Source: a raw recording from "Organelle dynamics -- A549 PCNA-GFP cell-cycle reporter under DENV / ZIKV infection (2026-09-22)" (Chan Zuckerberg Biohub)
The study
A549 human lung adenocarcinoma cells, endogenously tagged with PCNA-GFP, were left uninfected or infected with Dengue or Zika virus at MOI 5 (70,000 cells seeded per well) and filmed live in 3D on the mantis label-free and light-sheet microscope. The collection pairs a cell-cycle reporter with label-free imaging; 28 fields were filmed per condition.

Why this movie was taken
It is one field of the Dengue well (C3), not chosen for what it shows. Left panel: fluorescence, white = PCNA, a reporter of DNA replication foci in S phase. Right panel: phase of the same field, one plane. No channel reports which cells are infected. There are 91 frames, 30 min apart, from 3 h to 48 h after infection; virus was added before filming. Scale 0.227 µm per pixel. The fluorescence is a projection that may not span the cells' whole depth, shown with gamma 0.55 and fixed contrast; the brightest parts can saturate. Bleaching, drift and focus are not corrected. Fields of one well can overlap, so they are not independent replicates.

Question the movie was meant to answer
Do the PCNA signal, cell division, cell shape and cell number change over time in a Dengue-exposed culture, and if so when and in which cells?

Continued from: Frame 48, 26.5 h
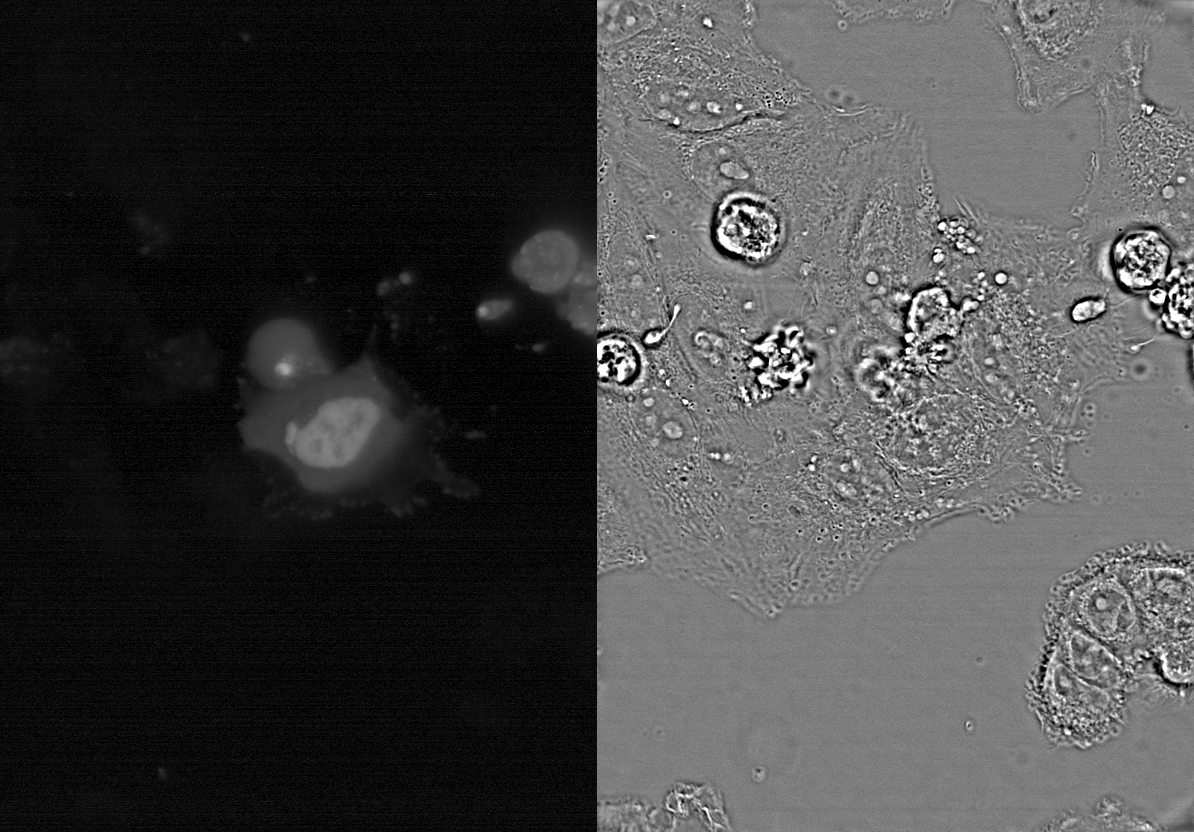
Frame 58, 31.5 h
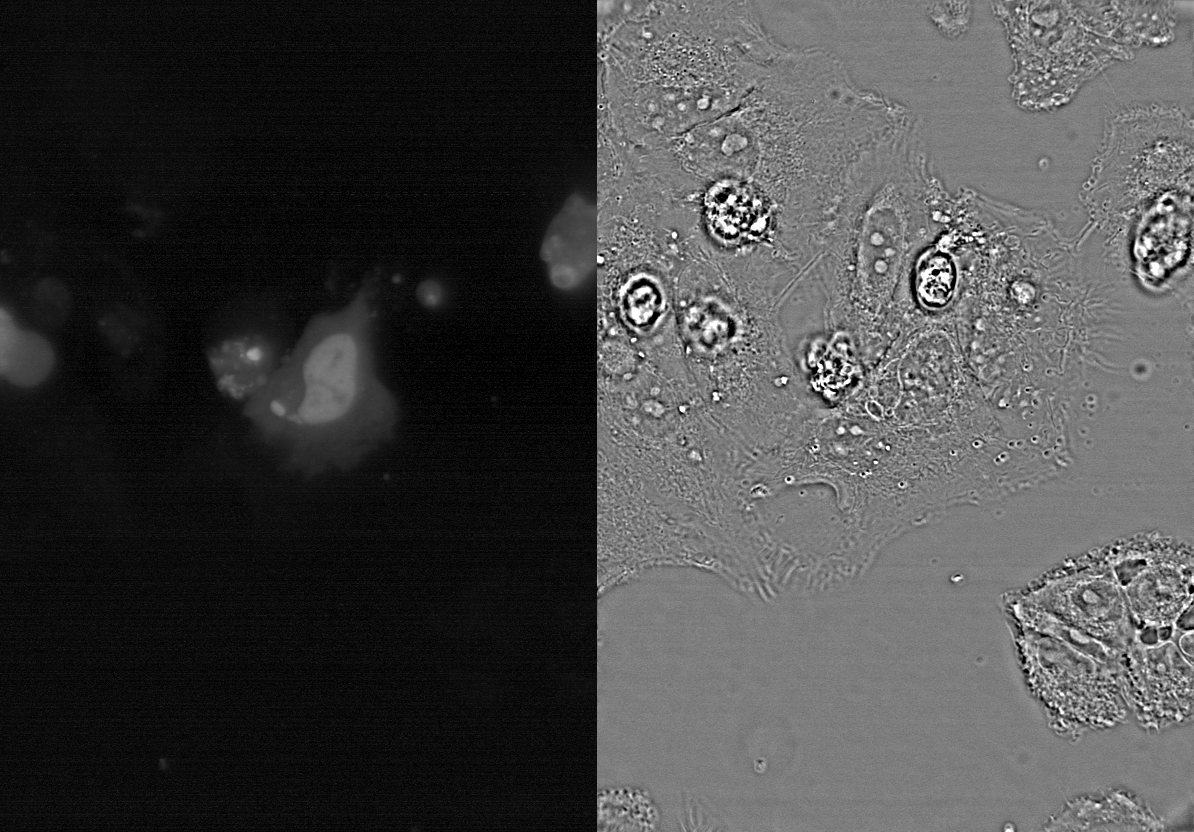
The culture still divides while its dead cells decay. In the lower island, the cell that rounded at 26.5 h is flat again by 27.5 h, consistent with division. A flat cell at the upper edge contracts at 27.5 h, is a smooth sphere with radiating retraction fibres by 28.5 h, and at 29 h has been replaced by two spreading, blebbing bodies, so it divides.

The first pair's dead daughter goes through secondary necrosis, as its membrane fails and soluble PCNA escapes. Its dim sphere balloons by 27.5 to 28 h, then fades by 30 h, leaving a granular remnant with the bright spot. That spot is probably PCNA held in condensed chromatin or an aggregate.

Its surviving sister keeps a smooth, focus-free nucleus about 25 h after birth, so prolonged G1 or arrest becomes more likely. The cell narrows and its nucleus elongates. The small PCNA body rounds and moves beyond the nuclear margin, favouring a micronucleus, though a thin bridge cannot be excluded.

The second pair's rounded sister does not divide in 5 h: its PCNA sphere gains bright inclusions, then becomes ragged, which supports death. The unlabelled dead cells stay rounded and granular. The surrounding cells mostly stay flat with intact nuclei, so loss remains selective; Dengue is a possible cause. A smooth, PCNA-bright body also enters the field, its state unclear.

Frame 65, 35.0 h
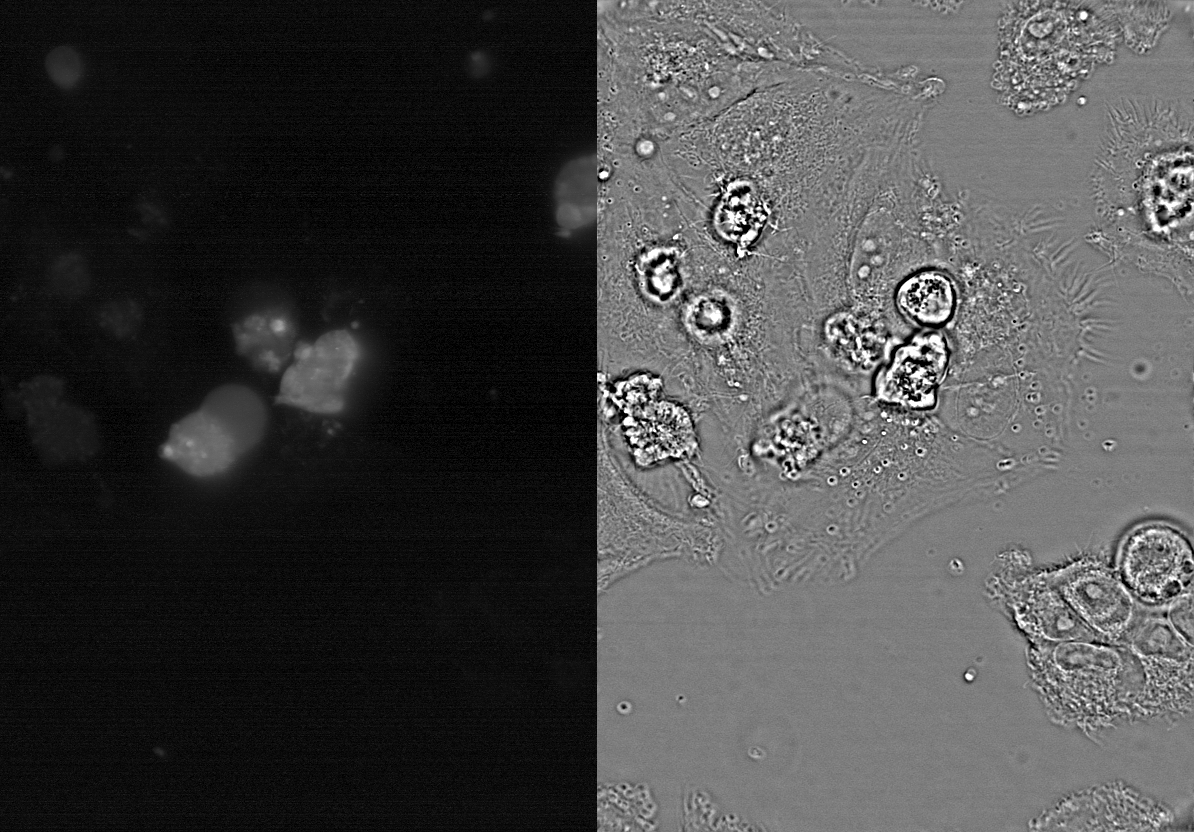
The last PCNA-bright spread cell, the survivor of the first division, probably dies about 28 h after birth. It is still flat at 34 h, with a smooth, focus-free nucleus, then collapses within half an hour into a blebbed mass and is compact and angular by 35 h. Mitosis is unlikely: no S phase was seen since birth, the blebs are ragged and PCNA is lumpy. Before collapse, its small PCNA body becomes thin and fragmented, then an irregular patch appears below the nucleus at 34 h, possibly a disrupted micronucleus or nuclear herniation. Damage from its faulty mitosis and Dengue both remain plausible causes.

The smooth PCNA-bright body probably moves in beside it by 34 h as a granular mass with a pale balloon, suggesting a detached, dying cell with a membrane blister. A weakly labelled cell at the left edge also collapses between 33 and 34 h.

In the lower island, one cell rounds smoothly by 34.5 h, probably entering mitosis, so deaths still coexist with possible cycling.

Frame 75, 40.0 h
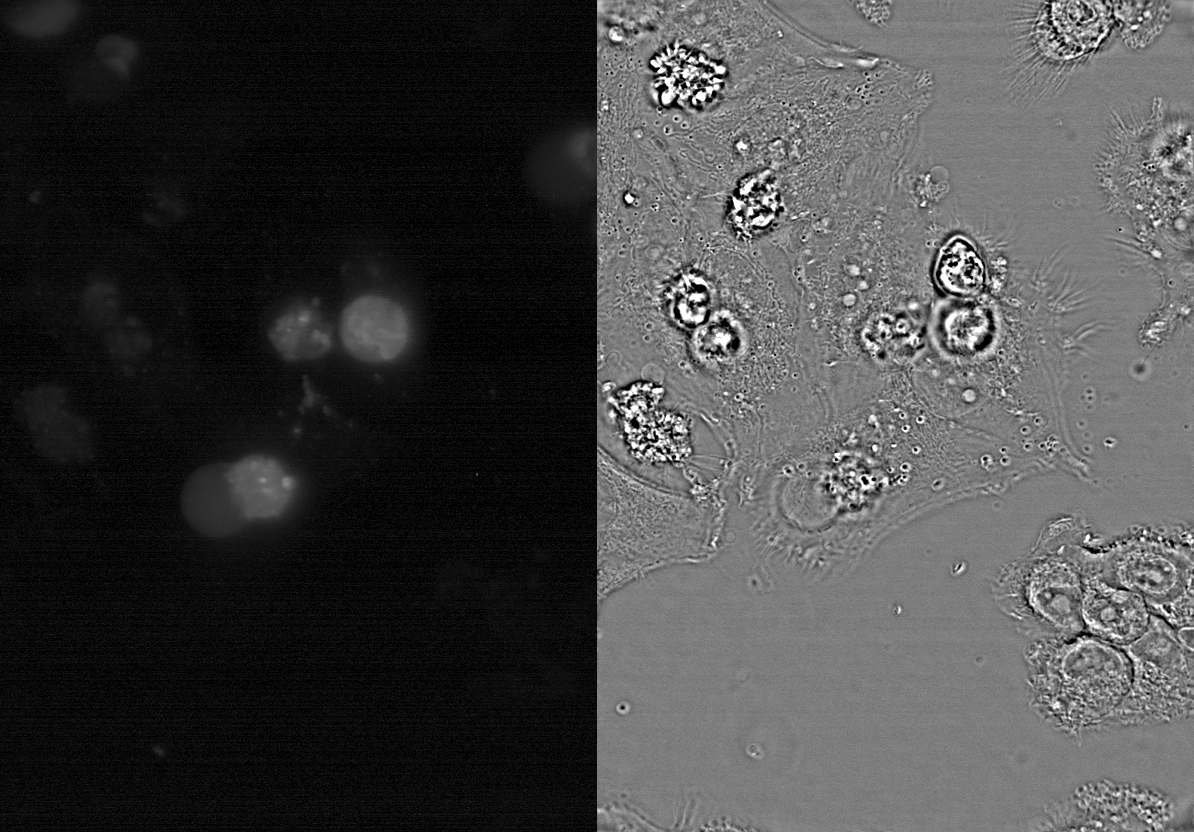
The collapsed survivor of the first division neither divides nor respreads. Its angular body draws into a spindle by 36 h and a smooth sphere by 37.5 h, filled with slightly mottled PCNA. This smooth form looks more mitotic than it did at 35 h, but the preceding blebs and 2.5 h as a sphere with no clear plate favour death. Its PCNA stays bright, so its membrane probably remains intact, before the leakage seen in its sister.

The PCNA-positive cell at the right edge grows a smooth, dim balloon by 38.5 h, like the granular mass, whose own blister persists. Soluble PCNA probably flows into such blisters, while brighter PCNA remains with condensed material.

A weakly labelled upper-left cell also collapses, flat at 37.5 h and blebbed by 38.5 h. In the lower island, by contrast, the cell that rounded at 34.5 h becomes two round bodies side by side at 35.5 h, which flatten by 36 h: it divides normally about an hour after rounding. Loss continues, but division does too, and many flat cells keep their spread form.

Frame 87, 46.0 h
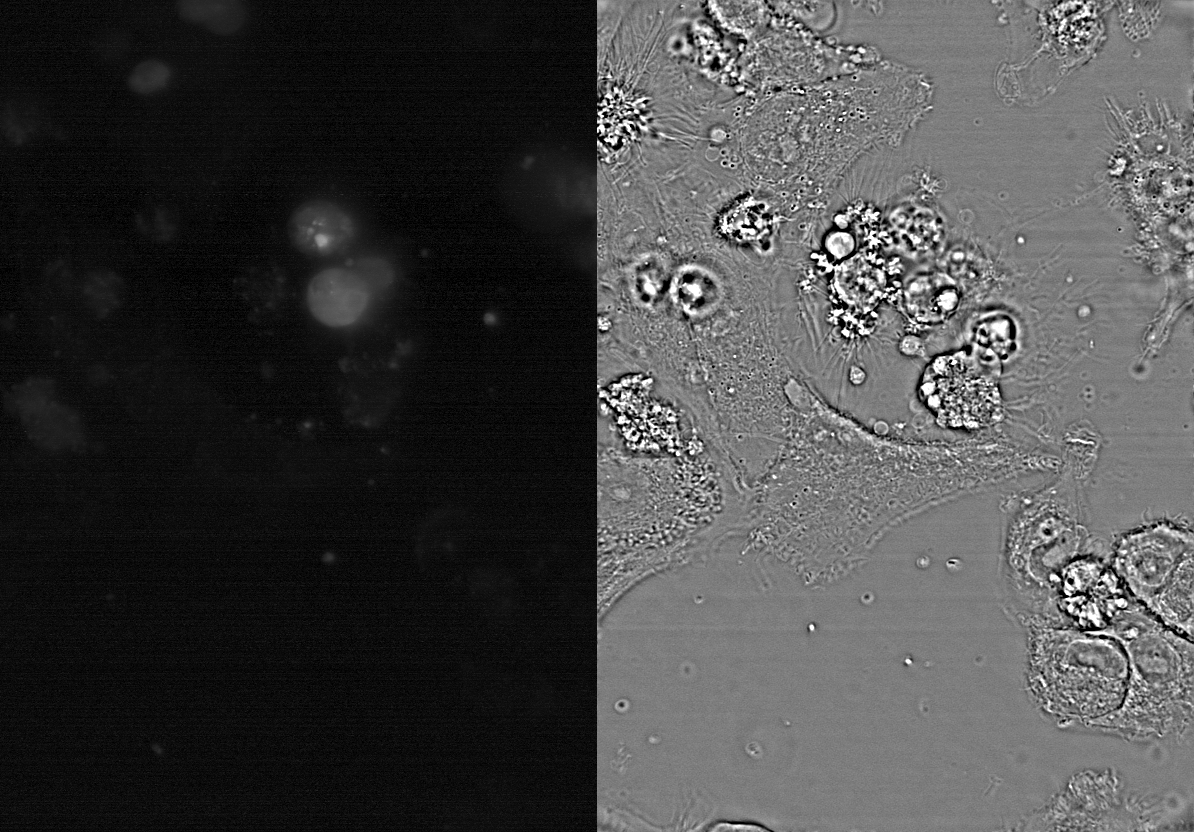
Death accelerates in the centre and reaches the lower island. A flat cell at the upper right edge contracts at 40 h and is a ragged body with a balloon by 40.5 h. A broad, unlabelled flat cell beneath the PCNA-bright bodies collapses between 42 and 43 h and rounds into a blebbed mass by 44 h. PCNA-channel puncta are scattered around this mass, perhaps debris it had engulfed, though autofluorescence is possible. Its upper neighbour collapses by 45 h and grows pale balloons by 46 h, leaving fibres on the cleared ground. One island cell becomes a cluster of blebs by 45 h without respreading so far, and another cell at the upper left edge collapses too.

Division has not stopped. A flat upper-left cell contracts at 45 h, is smoothly round at 45.5 h, and a flat cell with a blebbing margin lies there by 46 h. Rounding and respreading within an hour fit mitosis, not death, though only one daughter is clearly in view.

The granular mass with the blister disappears by 42 h, uncovering an intact nucleus in the flat cell below, so the mass lay on top and probably detached, though lysis is possible.

The first pair's survivor shrinks and gains a dimmer lobe by 42.5 to 43 h. The unequal brightness fits a membrane blister filling with soluble PCNA better than a daughter cell. Clustered deaths could reflect viral spread, shared stress or lost contacts; infection remains unmarked.

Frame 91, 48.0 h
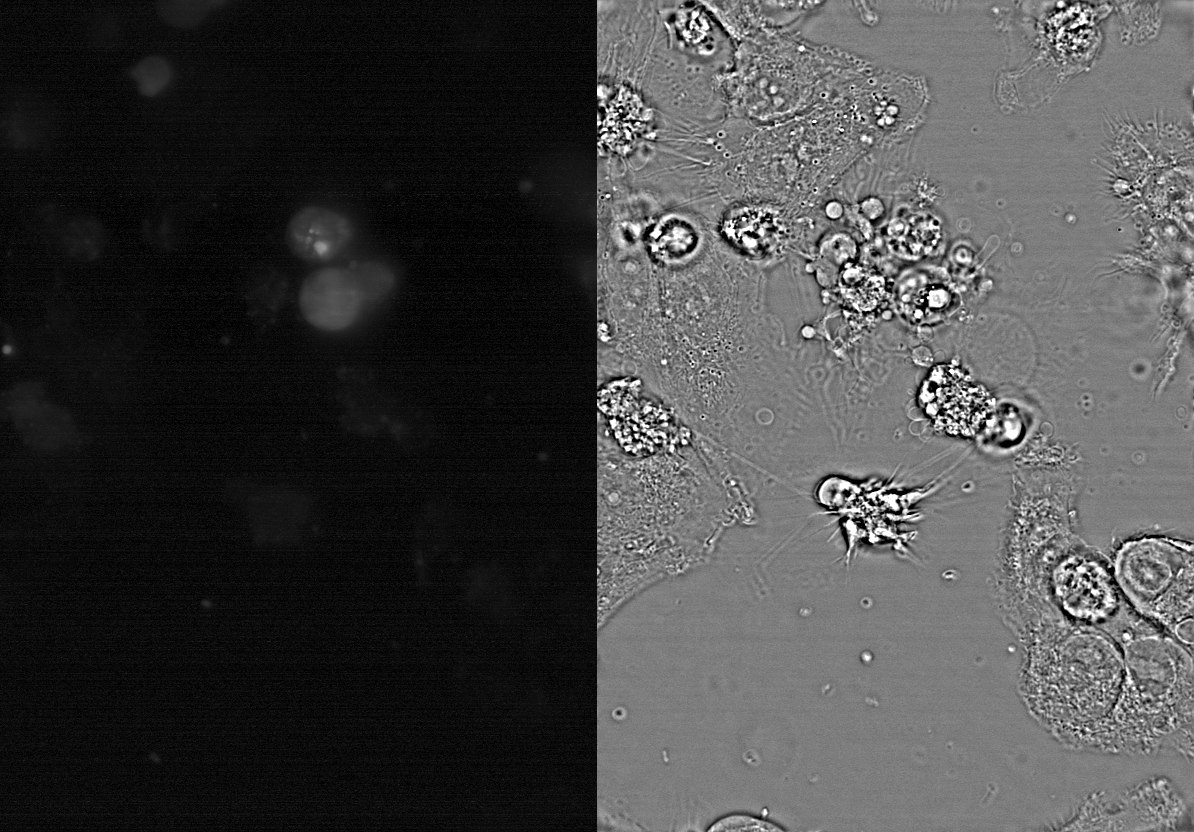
Death takes the broad flat cell that had bridged the central dead cluster and the lower island. It is spread at 46 h and a blebbed ball by 46.5 h, held by long retraction fibres. Its weak PCNA becomes a diffuse patch, as expected when a thin cell rounds up. By 48 h it is spiky with a smooth blister, so an apoptosis-like collapse fits better than mitosis.

The mass that rounded at 44 h inflates a pale balloon by 46.5 h, which expands and then loses contrast by 48 h, probably as its membrane fails. Its upper neighbour's ragged blebs become smooth vesicles around a smaller body. The two PCNA-bright bodies stay bright, so they probably still retain PCNA.

The island's dead cell compacts among flat neighbours, possibly being engulfed. The upper-left cell that rounded at 45.5 h is now flat with a clear nucleus and nucleoli, supporting a completed division.

Overall, death grows through the movie but division continues beside it to about 46 h. With the brightly labelled cells dead, absent foci no longer measure S phase, and without an infection marker Dengue remains only a plausible cause.

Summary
PCNA-GFP shows replicating DNA as nuclear foci and mitosis as signal filling the rounded cell, but only one small lineage was bright enough to follow well. One bright cell lost its late-S foci by 4 h and was in mitosis at 6 h. The other, in G2 at 3 h, carried a micronucleus into mitosis by 5.5 h. Both had divided by 6.5 h, and their daughters rebuilt nuclei by 8 h. In one pair, the daughters held foci from 10.5 to about 15.5 h and from 14 to about 17.5 h. The other pair never showed main-nucleus foci. All four bright daughters were probably lost: at 16 h, at 18.5–19 h, from about 24.5 h, and at 34.5–35 h; the third had lost half its nuclear PCNA by 21 h. Weakly labelled cells divided around 8.5–13.5, 19.5 and 29 h, at 35.5 h and probably near 27 and 46 h. Dying cells contracted, blebbed, rounded and often formed balloons; one leaked its PCNA by 30 h. Collapse spread through the centre from 42 h, clearing ground by 48 h, though several flat cells remained.

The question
The movie answers partly. Replication, division, shape and apparent cell number all change with time. Foci at 3 h and 10.5–17.5 h, and divisions from 6 h to about 46 h, show that exposure did not stop these cells cycling. Deaths appear from 16 h, in bright and weakly labelled cells, and intensify at 42–48 h. Falling PCNA signal mainly reflects loss of bright cells, possibly with bleaching, so it cannot show a population-wide S-phase arrest. Cells were not counted, and some crossed the field's edge. In two uninfected fields of a neighbouring well, the open ground (about 24% at 3 h) closed completely and nuclei still held foci at 38–48 h; here bare ground fell only from 47% to about 31%, and a second field of the Dengue well also filled with rounded, refractile bodies. That fits virus-induced loss, but starting density differed, each condition is one well, and no marker shows infection, so no single death can be attributed to Dengue.

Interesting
1. A micronucleus kept clumpy PCNA into mitosis, and puncta passed to both daughters. One died at 16 h; the other showed no S phase for about 28 h and again carried a small PCNA body. Under-replicated DNA may cause damage and p53 arrest, although fragments of ruptured micronuclei usually go to one daughter (PMC10307639). The inheritance is fairly sure, the cause is not. Test with H2B and p21 reporters, γH2AX staining and p53 knockout, with and without virus.

2. One daughter entered S after about four hours of G1 and held foci for only about five; both sisters finished S yet collapsed without clear mitosis, one about 2.5 h later and the other about 6.5 h later, after PCNA left its nucleus for the cytoplasm. Incomplete replication or a failing nuclear envelope could link these events, but the adherent clump may have harmed the first. Confidence is high for the timing, low for the cause. Test by tracking many lineages, with checkpoint and nuclear-envelope markers and an infection reporter.

3. Late deaths cluster centrally, while the compact lower island divides at 19.5, probably near 27, and at 35.5 h and loses one visible cell, at about 45 h. This could reflect local viral spread, lost contacts or chance; confidence is moderate for the pattern and low for its cause. Test with viral antigen staining, caspase and membrane-permeability dyes, and spatial statistics across independent wells.

